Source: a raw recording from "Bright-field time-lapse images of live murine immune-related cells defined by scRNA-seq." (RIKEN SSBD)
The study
The depositors filmed single live mouse cells, isolated each with an automated cell picker, and assigned its type by single-cell RNA sequencing. One set covers three cell lines (T cell, leukemia, hematopoietic progenitor); the other covers primary blood CD4+ T, CD8+ T and B cells.

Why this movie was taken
It is one recording of many in a collection that pairs label-free movies with sequencing-defined cell types, and was not chosen for any event. It shows one cell typed as the leukemia line; the lines were apparently imaged as a mixture (inferred from the file name). No treatment, stimulus or control is recorded; medium, temperature and substrate are unknown. Greyscale bright field, one focal plane, 20x objective, inverted microscope; brightness is optical contrast and depends on focus, not a reporter. 30 frames, 1 min apart, 0 to 29 min. Field 32 x 32 µm, enlarged 4x from 100 x 100 px to 0.08 µm per pixel, with fixed contrast; no frames dropped or averaged. The crop appears re-centred on the cell in each frame (inferred), so travel cannot be measured and debris may shift with the crop. Any other cell in view is of unknown type.

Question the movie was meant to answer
What do the outline, surface and internal texture of this live cell look like over 29 min, and do they change?

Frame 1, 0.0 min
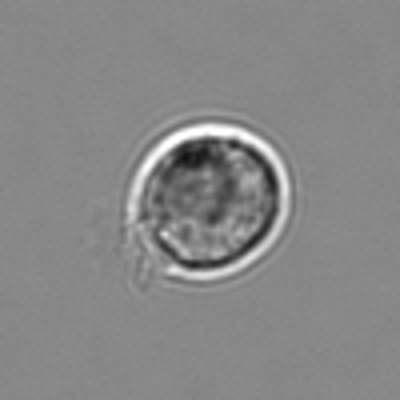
This is a single mouse leukemia-line cell, a blood-derived cell that normally grows in suspension or only loosely attached. In such cells, a contractile actomyosin cortex under the membrane, working against internal pressure, keeps the body round. Where actin polymerisation outpaces that tension, or membrane detaches from cortex, the surface can put out thin sheets, ruffles or blebs. Inside, a large nucleus typically leaves limited cytoplasm for mitochondria, vesicles and granules. Nothing is labelled, so contrast comes from refractive index and focus, and the recording asks how much outline and texture change in an unperturbed half hour.

At the start the cell is rounded, about 11–12 µm across, with a sharp, smooth edge around most of its circumference, which suggests an intact membrane and a thick, weakly spread body. The surface is already polarised: at one site the steep edge is interrupted, the body is slightly flattened, and a faint, folded projection extends about 4 µm outward. Its low contrast fits a thin lamellipodium or ruffle, although a trailing tail, a collapsed bleb or attached debris remain possible until it is seen to move. The interior is granular, with a dense patch near the border a little over a quarter-turn from the projection, probably clustered organelles; the nuclear boundary cannot be drawn confidently.

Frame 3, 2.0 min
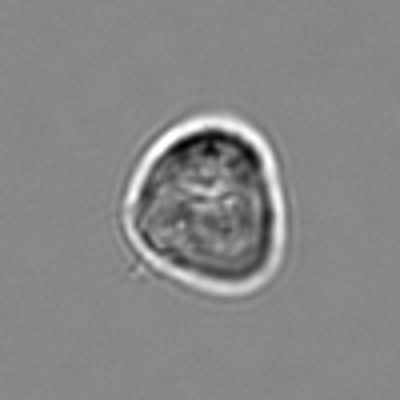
The cell is remodelling its cortex from minute to minute, drawing in one protrusion, disturbing its surface elsewhere, then changing the shape of the whole body. The folded projection is gone from its original site within a minute, while a smaller ruffle- or bleb-like break in the edge appears about 70° away. Simple in-plane rolling does not explain this, because the dense internal patch stays near the same pole and shifts slightly the other way; out-of-plane rolling remains possible. Such turnover fits a live actin-driven ruffle or bleb better than passive debris.

By 2 min the second site has smoothed over and the cell has become a blunt, rounded triangle, about 1 µm longer. A tiny tuft now stands beside its flattened side, back near the site of the first projection, so that stretch of surface may be prone to fold. Uneven actomyosin tension is probably squeezing cytoplasm toward the broader end. The interior shifts too: dark material spreads into a crescent beneath the narrower pole, and a bright curved band crosses mid-cell, perhaps a nuclear fold, though a focus change could contribute.

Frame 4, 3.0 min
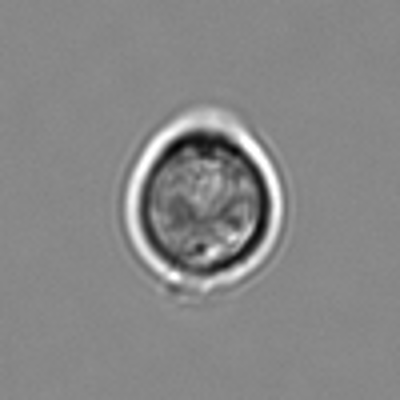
The cell has undone its triangular shape within a minute, pulling in its corners and flattened side to become a rounded, slightly pointed oval. Such fast recovery fits a cortex whose tension evened out again, so the earlier distortion was a transient imbalance rather than the start of stable spreading. The body's outline is slightly smaller and its dark rim thicker and more even. The same volume rounding up into a taller cell could look like this, but rim thickness follows focus as well as height, so the rim cannot decide it.

Surface activity now sits at two opposite poles. Over the narrower pole, the sharp edge blurs into a shallow, pale cap, probably a low bleb or thin lamella. At the other pole, the edge breaks over a few micrometres beside a small tuft, either a new ruffle or the earlier tuft displaced.

The dense patch stays under the narrower pole, but the mid-cell band has vanished and bright and dark granules appear near the opposite edge. The vanished band argues against a fixed nuclear fold, unless the nucleus turned or left focus.

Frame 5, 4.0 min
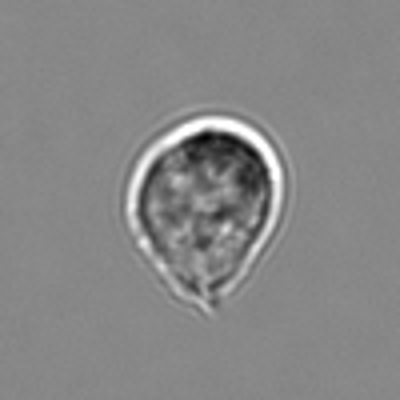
The cell has lost its rounded form within a minute and drawn out into a teardrop, its taper reversed: the formerly narrower pole is now broad, and the pole with the tuft tapers to a point. The body lengthens to about 13 µm, and a thin, slanting process extends some 1–2 µm beyond it. Cortical tension probably dropped at this site or contraction rose along the flanks, pushing cytoplasm into the taper. A uropod-like tail or a small adhesion holding the tip would look similar; without a measure of travel, the frames cannot separate these.

The pale cap at the opposite pole has resolved into a sharp edge, consistent with a short-lived bleb or lamella being absorbed. Along the tapering flanks the dark rim thins, suggesting a flatter cell margin there, and one flank carries small bead-like surface bumps.

Dense material stays at the broad pole but now spreads down one side, so the cell's internal asymmetry has kept its direction while only the outline reversed. The rest of the interior looks more coarsely mottled. Organelles have probably been redistributed, though focus may contribute.

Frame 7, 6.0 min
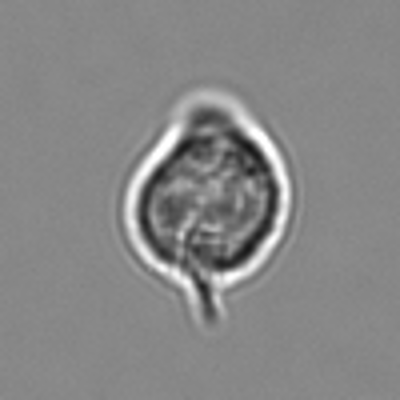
The cell has rounded up, then put out protrusions at opposite ends of one axis. By 5 min the teardrop taper has been drawn back into the body, leaving a short striated tuft at its old tip, while a faint pale cap rises at the opposite pole. A minute later that cap is a smooth, blunt bulge about 5 µm wide and 3 µm long. Its fairly uniform interior fits a bleb: cytoplasm pushed out where the cortex weakened or detached. A broad actin-filled pseudopod is also possible, and its soft edge suggests it lies thin or out of focus.

At the tuft, a narrow stalk about 3–4 µm long now projects and continues as a fold across the body, suggesting a pleated membrane sheet or tail rather than a simple spike. Its return at much the same pole favours a persistent tail-like or anchored site. The pairing resembles a front and uropod, but migration cannot be tested here. The dense polar patch has become less compact, although focus may contribute.

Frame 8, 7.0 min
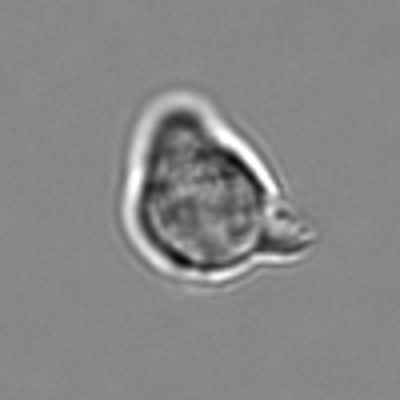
The cell is filling its bulge with cytoplasm and reorganising its tail-like process. The neck has widened until one flank runs straight into the body, and mottled material now occupies the bulge's base, leaving a shallow notch only on the other flank. A bleb being refilled and reinforced by cortex would look like this, but persistence beyond a minute and broadening without retraction make a pseudopod somewhat more likely than before.

The narrow stalk and its fold are gone. A wedge-shaped process about 4 µm long now leaves the body roughly 75° away, with a small dark granule or pleat inside. Because the bulge shifted far less, in-plane rolling alone cannot explain this. A thin sheet may have swung and opened from edge-on to face-on, or one process retracted as another grew. This weakens the earlier idea of a fixed tail site.

A rounded region about 8–9 µm wide stays in the body, with the protrusions formed around it. It could be the part held up by the nucleus, but the bright arc along its edge runs parallel to the cell margin and may be an optical fringe, so no nuclear border can be drawn.

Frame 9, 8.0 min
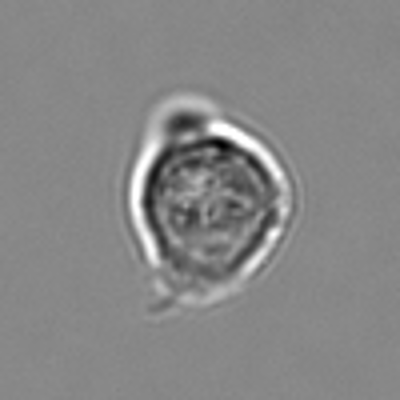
The cell has pulled much of its cytoplasm back into a compact body, reversing the previous minute's broadening. The bulge has shrunk to a blurred cap about 4 µm wide at the same pole, and a dark, continuous body edge now runs beneath it. Cortical contraction probably squeezed the bulge's contents back, leaving a small remnant. This weakens the pseudopod reading and makes a bleb-like protrusion more plausible again, although a lobe tilted out of focus, or a fresh bleb at the same site, would look similar.

The wedge has gone too, leaving a blunt corner with a faint gap in the rim. Meanwhile a thin process about 2–3 µm long has appeared roughly 100° away, beside a pole whose edge is soft and pale, as a thin membrane fold would be. With the cap nearly stationary, simple in-plane rolling cannot explain this; sheet turnover or sweeping around the surface could.

The interior looks more finely granular, perhaps from a change in height or focus, and still shows no secure nuclear border.

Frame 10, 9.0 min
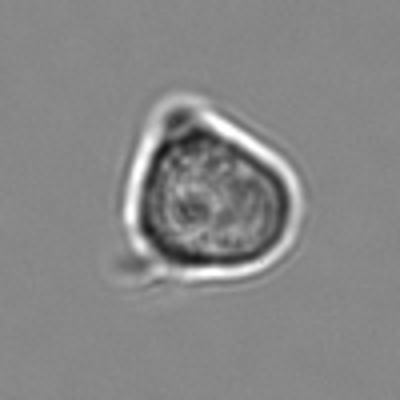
The cell has pulled its margin taut between two persistent protrusion sites and a broad, rounded end, making a blunt triangle again. Uneven cortical tension could do this, with contraction straightening the flanks. The cap stays at the same pole for a fourth minute but is narrower, about 3 µm, and the body now tapers into it, with a faint curved line still marking its base. Blebs in other cells usually retract within a minute or two, so this is more likely a small lasting lobe, or one repeatedly re-inflated, than a single bleb.

The rim gap left by the wedge has closed, and the soft pole has become a steep, thick-rimmed edge, as if the thin membrane there was drawn in or lifted. The thin process persists nearby but is shifted and blurred, probably swinging out of focus.

Inside, a pale ring about 4 µm wide now surrounds a dark patch present a minute ago, possibly a nucleolus or organelle cluster; the fine concentric lines near the edge may be diffraction.

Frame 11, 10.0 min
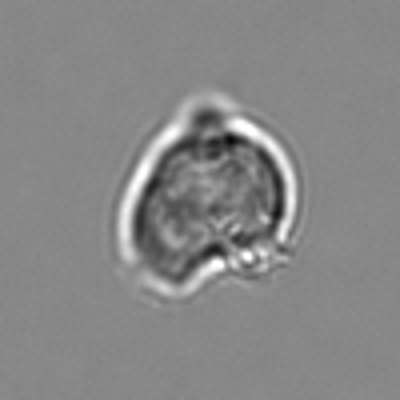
The cell has broken its taut triangular outline by pushing out one lobe while its surface folds inward beside it. A blunt, mottled lobe about 5 µm wide now occupies the corner where the thin process had been, so cytoplasm has probably flowed into that site and absorbed or hidden the process. Next to it, the formerly smooth margin is notched by about 2 µm and ends in a cluster of bright and dark beads some 5 µm long. Short lines fan into the body from the notch, as puckered membrane would look: local cortical contraction probably drew the margin in and crumpled the excess membrane. A fresh ruffle or cluster of small blebs is also possible. The one-sided notch alone is not evidence of division.

The cap persists for a fifth minute despite this upheaval, which supports a lasting lobe. The pale ring and its dark patch are no longer distinct, weakening the nucleolus reading, though focus may contribute.

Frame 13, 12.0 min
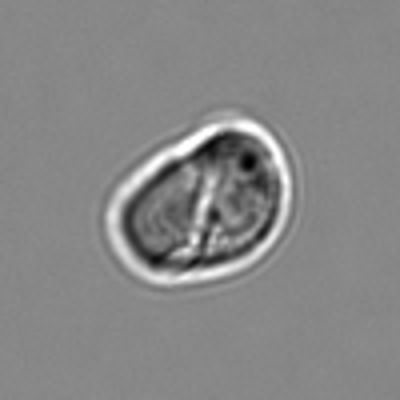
The cell is moving its folded membrane around the body, then smoothing its outline while a crease appears across its face. By 11 min the lobe and deep notch are gone, and the beaded fringe lies on the former lobe side, widened to roughly 8 µm. This favours a mobile, actin-rich ruffle over a local pucker fixed in place. Since the cap stays put, the body may instead have rolled about an axis through it.

A minute later the fringe has left the outline, the cap has sunk to a faint pale trace, and a ridge about 7 µm long crosses the elongated body, ending in small pleats near one margin. The ruffle has probably swept or rolled onto the upper or lower face, though a nuclear cleft could look similar. A shallow indentation on only one flank is weak evidence for a cleavage furrow. The lobe under the cap has probably been drawn in or tilted out of view, but its site is not yet clear of the outline. A new dark spot, about 1.4 µm wide, could be a vesicle, a droplet or a protrusion seen end-on.

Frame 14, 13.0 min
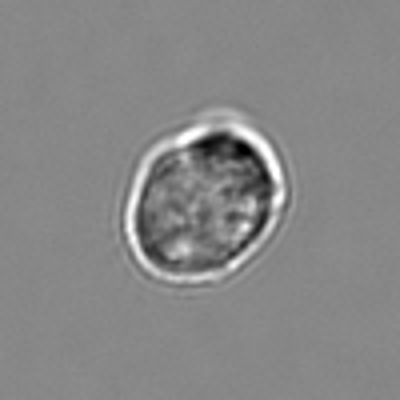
The cell has relaxed its creased, elongated form into a compact, slightly angular oval, shortening by roughly 1.5 µm. The ridge and its pleats are gone, and a mottled interior fills the space, as expected if a surface fold was smoothed out or carried out of focus. Loss of the crease without a deepening flank indentation further weakens cleavage, and makes a permanent nuclear cleft less likely, although the nucleus could have turned.

A pale cap about 4 µm wide and 1 µm high stands at the familiar pole, slightly clearer than its trace a minute earlier, so a persistent lobe moving in and out of focus remains plausible. Dense material gathers in a crescent beneath this pole and probably includes the former dark spot, now against the margin, which favours an internal body over a protrusion seen end-on. Elsewhere the dark rim thins, suggesting a flatter margin or altered focus, and a small break in one flank could be a new ruffle or bleb.

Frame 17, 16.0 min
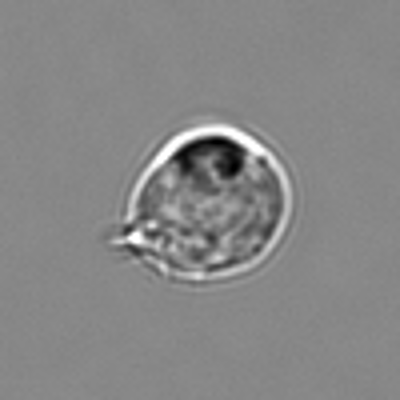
The cell keeps a stable dense pole while its folded membrane moves around the opposite half of the body. By 14 min a stalk about 4 µm long has emerged from the smooth margin, and an angular crease crosses the cell's face to the neighbouring flank. A minute later that stalk is gone and a forked fan, some 6 µm across, spreads roughly 100° away, near where the crease met the edge. The crease was probably the same sheet, or a connected one, seen face-on; separate ruffles growing and retracting, or rolling about an axis through the dense pole, remain possible.

The body is drawn toward the fan with concave flanks, then rounds up by 16 min as the fan narrows to a spike about 2 µm long, with pleats along the adjacent margin. Contraction probably gathered the sheet, or it turned edge-on.

At the dense pole, the cap fades into a steep edge, probably absorbed or refocused. A distinct dark spot reappears within the crescent, supporting an internal vesicle or droplet.

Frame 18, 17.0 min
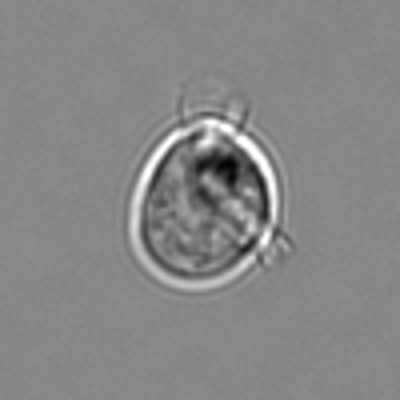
The cell has pushed out a thin-walled dome at its dense pole and smoothed the flank that carried the spike. The dome is about 5.5 µm wide and 3 µm tall, with a small side compartment. Its interior is as pale as the medium, its outline is a fine line, and the body edge continues beneath it. The earlier bulge at this pole had a dark interior and a broad bright edge, so this looks like a much thinner structure, probably a folded membrane sheet like the pleats elsewhere. A bleb filled with organelle-poor fluid is also possible. Recurrence here of outward membrane, thick or thin, fits a locally permissive cortex, but does not show that one lobe persisted.

The body lengthens by over 1 µm toward the dome and narrows slightly, as flank contraction would do. The dense mass has drawn inward from the margin and curls around a pale core, so the dark spot no longer stands alone, weakening the single-vesicle reading.

The spike has gone, and a pleated tuft about 3 µm wide sits roughly 130° away. Streaks across the body lead to it, consistent with a folded sheet sweeping over the face, or with the cell rolling about its dense-pole axis.

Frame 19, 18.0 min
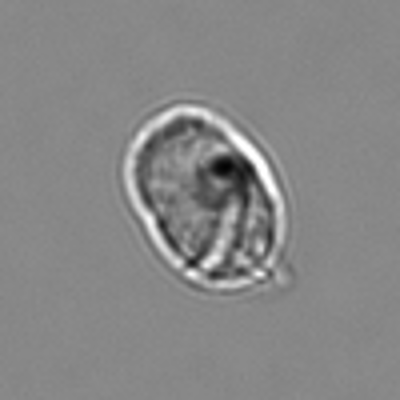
The cell has lost the dome and drawn its body out toward the tuft, so its long axis no longer runs through the dense mass. It is now an oval about 1.5 µm longer and nearly 1 µm narrower, with straighter flanks, as cortical contraction along the sides would produce. The dome may have folded away as a thin sheet, been reabsorbed as a bleb, or tilted out of focus. The dense mass and tuft moved little, so reshaping of the outline explains more than in-plane rolling does, and the dense mass now lies along a flank.

A curved ridge about 5–6 µm long runs from the dense mass to the tuft-bearing end, where the margin is beaded and the tuft has shrunk to a blurred remnant. The earlier streaks have probably become this larger membrane fold as the sheet swept over the face; a nuclear cleft remains possible.

A compact dark spot, about 2 µm wide, is distinct again beside a grey ring, so the vesicle or droplet reading regains support, though focus could sharpen it.

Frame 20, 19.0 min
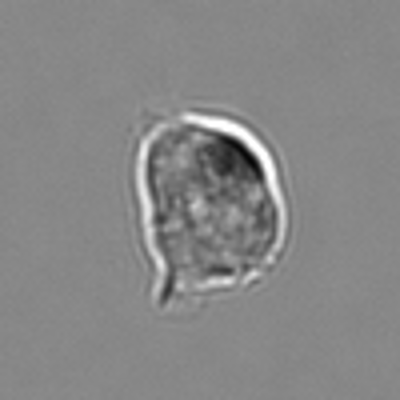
The cell has lost the fold across its face and put out a process at the margin while its body shortens. The curved ridge is gone, and a tapered, grooved process about 3 µm long now leaves the outline near where the ridge met the edge, roughly 70° from the old tuft. This supports a mobile membrane sheet, seen face-on and then edge-on, over a nuclear cleft, although separate retraction and regrowth or some rolling could look similar. Beside the process, the end of the body is flattened and its rim broken into beaded segments with faint material outside, probably a thin, crumpled part of the same sheet.

The body is about 1–1.5 µm shorter and up to 1 µm broader, as relaxation of flank tension would allow. The dense flank bulges smoothly with a thick rim. The sharp dark spot has given way to a diffuse patch beside a marginal crescent, so a discrete vesicle is again uncertain; turning or focus could explain the change. A weak rim with a faint fringe near the opposite end may be another low ruffle.

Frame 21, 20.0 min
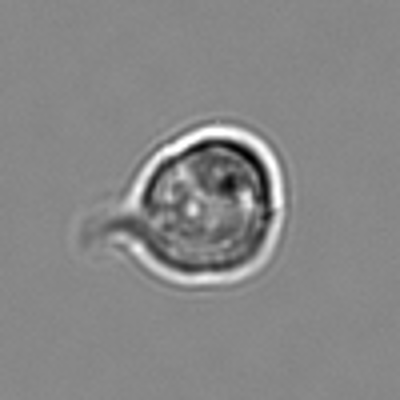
The cell has tightened into a nearly round body and gathered its loose membrane into a single tail-like process. The body is about 1.5–2 µm shorter, and the flattened, beaded end has become a smooth, thick-rimmed curve, as expected if cortical contraction drew in or gathered the crumpled sheet. The thicker rim may also reflect focus, so it does not by itself show a taller cell.

The process is now about 5 µm long, broad at its base and curved, with a blurred tip that probably lies thin or out of focus. It leaves the body roughly 50° from the earlier grooved process, while the dense region keeps a similar position. In-plane rolling therefore explains little, and sweeping or regrowth of the sheet fits better. The shape resembles a uropod, but this site is newly occupied and travel is unknown.

A compact dark spot, about 1.5 µm wide, stands out again within the dense region, so a discrete vesicle or droplet regains support. Sharper focus could also have revealed it.

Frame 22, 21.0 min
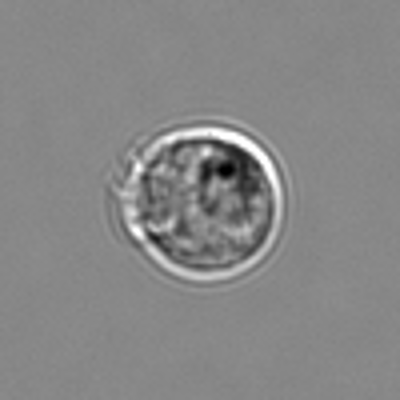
The cell has drawn in or folded away its tail-like process and rounded up almost perfectly, to a circle about 12 µm across. The 5 µm process is gone within a minute, and the margin on that side is now a beaded arc about 6 µm long with fine pleats reaching 1–2 µm outward. Cortical contraction probably gathered the process into crumpled membrane, although it could have fanned out or swung over the cell's face. Its rapid loss argues against a stable uropod.

The dark rim is thinner even though the body is rounder and its area nearly unchanged, so the cell's height cannot be read from rim thickness here; focus probably contributes.

Inside, the dark spot is rounder and sharper, about 1.3 µm wide, and lies about 1 µm from its previous position. Its persistence favours a discrete vesicle or droplet. A dark, curved strand now lies beside it, while the bright central granule has gone and the texture is coarser, through organelle movement, cell turning or a focus shift.

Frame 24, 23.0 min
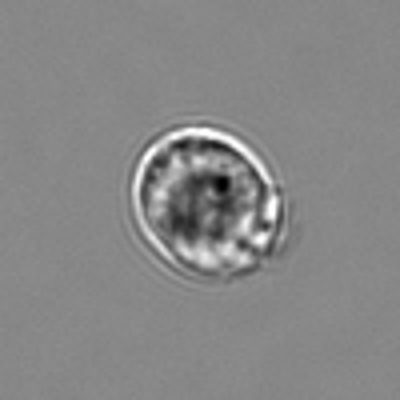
The cell is retiring membrane folds on one side while building a ruffled margin on the other. At 22 min the beaded arc has become a stalk about 3 µm long at nearly the same site, probably the pleated sheet gathered or seen edge-on, while a small break in the rim appears on roughly the opposite side. A minute later the stalk is gone and that second site has become a beaded, folded border about 6 µm long. The two sites coexisted, which weakens my single sweeping-sheet idea and favours separate actin-driven ruffles, although rolling out of plane could contribute. The body also becomes slightly oval, drawn toward the new border with straighter flanks, as uneven cortical contraction would produce.

The dark spot persists through all three minutes, strengthening the vesicle or droplet reading, and ends about 1 µm nearer the cell centre. Around it, dense material first gathers under the margin, then a dark central region with a bright mottled surround appears. This could be a nucleus with organelles around it, but the abrupt change suggests a shift in height or focus.

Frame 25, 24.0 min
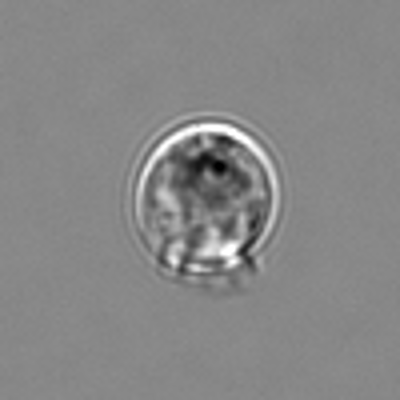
The cell has rounded up again, to about 11 µm across, while its ruffled border moves about 60–70° around the margin. The beaded site seen a minute ago is now a smooth, steep edge. The new border, about 7 µm long, occupies an adjacent stretch where the rim was already weak, so actin-driven ruffling probably spread into a neighbouring thin margin as the older part was drawn in. It is flattened like a chord, with dark clefts at both ends and faint material reaching 1–2 µm outward, as a thin, pleated sheet would look.

The dark spot persists at about 1.3 µm with its pale neighbour, but lies about 1 µm farther from the cell centre and has turned slightly the other way. In-plane rolling therefore fails to explain the border's move, though a tilt could contribute. Dense material now arches beside the spot, opposite the ruffle, restoring a front–back-like asymmetry. The dark central region has dispersed, weakening its reading as a fixed nucleus.

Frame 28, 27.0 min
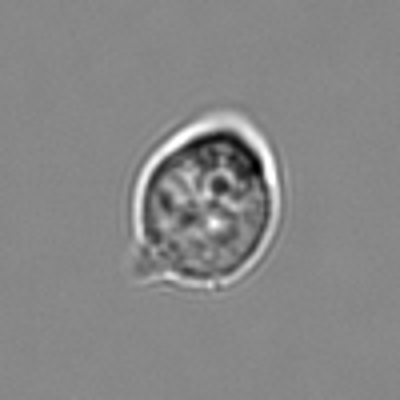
The cell dismantles its broad ruffled border, then rebuilds a smaller protrusion next to it while drawing its dense pole to a blunt point. By 25 min the border has become a smooth margin, leaving a nub about 60° away. A stalk about 2 µm long and a beaded margin follow at 26 min. At 27 min the stalk has shrunk to a small rim break, and a thin, mottled wedge with a base about 3 µm wide flares from the beaded stretch. The nub and beading came first, so local actin-driven ruffling probably expanded there, although a sheet opening face-on would look similar.

Roughly opposite the wedge, the dense pole bulges under a soft-edged rim and the flanks straighten, as uneven cortical tension would produce.

The dark spot survives all this, shifting about 1 µm inward. It now has a pale ring, probably from a focus change. A vesicle or droplet remains likely, but a nucleolus cannot be excluded.

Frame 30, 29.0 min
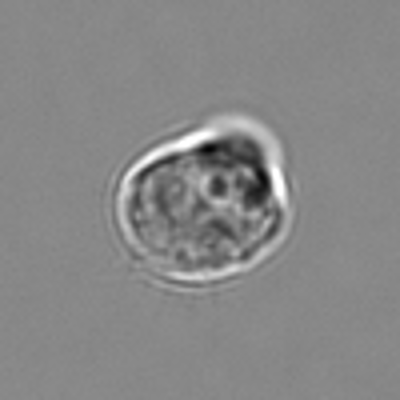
The cell spreads its wedge into a broad ruffle, then clears that margin while its dense pole swells. By 28 min the wedge has become a pleated, beaded fringe about 6–7 µm long, with a crease about 5 µm long crossing the nearby face, so actin-driven ruffling probably spread along the thin margin. A minute later the fringe is nearly gone and a double edge lines the flank near the former crease, perhaps sheet folded against the body.

The dense pole now bulges as a soft-edged dome about 6 µm wide, with dark patches at its base and a slightly concave flank beside it. Cortical contraction may be pushing cytoplasm into a weak cap, as with the thick bulge at 6–7 min; a lobe tilting out of focus is possible. The body broadens by just over 1 µm and shortens by about as much in the other direction.

The dark spot keeps its pale ring, but its core has paled and the cell's rim has thickened over the same minutes. A lasting shift in focus or height could therefore maintain the ring, and its persistence does not identify the spot: vesicle, droplet or nucleolus all remain possible. The recording ends with continual remodelling but no visible division or sustained spreading.

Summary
A rounded, suspension-type leukemia cell probably keeps its shape by balancing actomyosin tension in its cortex against internal pressure, while actin polymerisation throws out thin folds where that balance allows. No label shows these molecules, so the mechanism is inferred from shape and speed. The body averaged about 12 µm across at its bright edge, ranging from about 10 µm on its short axis to 15 µm when drawn out, and never settled. It began round with one folded projection (0 min), became a blunt triangle (2 min), rounded up, drew into a teardrop (4 min), and put out a broad bulge plus a wedge-shaped process (7 min). It returned to a compact oval (13 min), raised a thin-walled dome (17 min), grew a curved 5 µm process (20 min), and was nearly circular a minute later. Ruffled borders then formed and cleared at several sites (23–28 min), and a thicker dome rose at 29 min. Dense material and smooth bulges favoured one side, while pleated processes moved around the rest of the margin.

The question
The movie answers this partly. The outline is rounded but clearly changes: compare the near-round body at 0 min, the lobed body at 7 min, the compact oval at 13 min, the tailed cell at 20 min and the domed cell at 29 min. The surface alternates between smooth, steep margins and pleated ruffles or stalks, usually replaced within one or two minutes; the exception is a cap at the dense pole, visible from 5 to 14 min as it swelled and faded. The interior is granular, with a recurrent dense region and, later, a compact dark spot. Internal change and small size changes are less certain, because focus and cell turning also alter texture and apparent width, and the nucleus is never securely outlined. Two other recordings of the same line changed outline about half as much per minute, so this cell's activity cannot be taken as typical of the line. Travel cannot be measured.

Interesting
1. The dense region stayed on one side in almost every frame, and thick, smooth caps rose there (3, 5–14 and 27–29 min), whereas pleated folds mostly appeared elsewhere. This could mean a lasting polarity with a locally weak cortex. The long-lived cap outlasts a typical bleb, which retracts over 1–2 min (PMC4632591), so it may be a lobe or repeated blebs. The pale dome at 17 min is different, looking as thin as the folds. Confidence in the polarity is moderate; out-of-plane turning could mislead. Imaging F-actin, myosin and membrane in 3D, with mild myosin inhibition, would test whether the caps are blebs.

2. The thin processes change site and form within a minute (7, 20 and 21 min). They may be several actin-driven ruffles, since two sites coexisted at 22 min, rather than one stable uropod. Confidence is high for rapid change, low for mechanism. Imaging every few seconds, with Arp2/3 inhibition and a uropod marker, would separate sweeping from regrowth.

3. A dark spot about 1.3 µm wide, clear at 20 min and ringed by pale material from 26 min, persisted through the final ten minutes; similar spots came and went at 12, 16 and 18 min. It could be a vesicle, lipid droplet or nucleolus. Persistence is fairly sure, identity is not. DNA, neutral-lipid, endolysosomal and nucleolar stains with focal stacks would distinguish them.

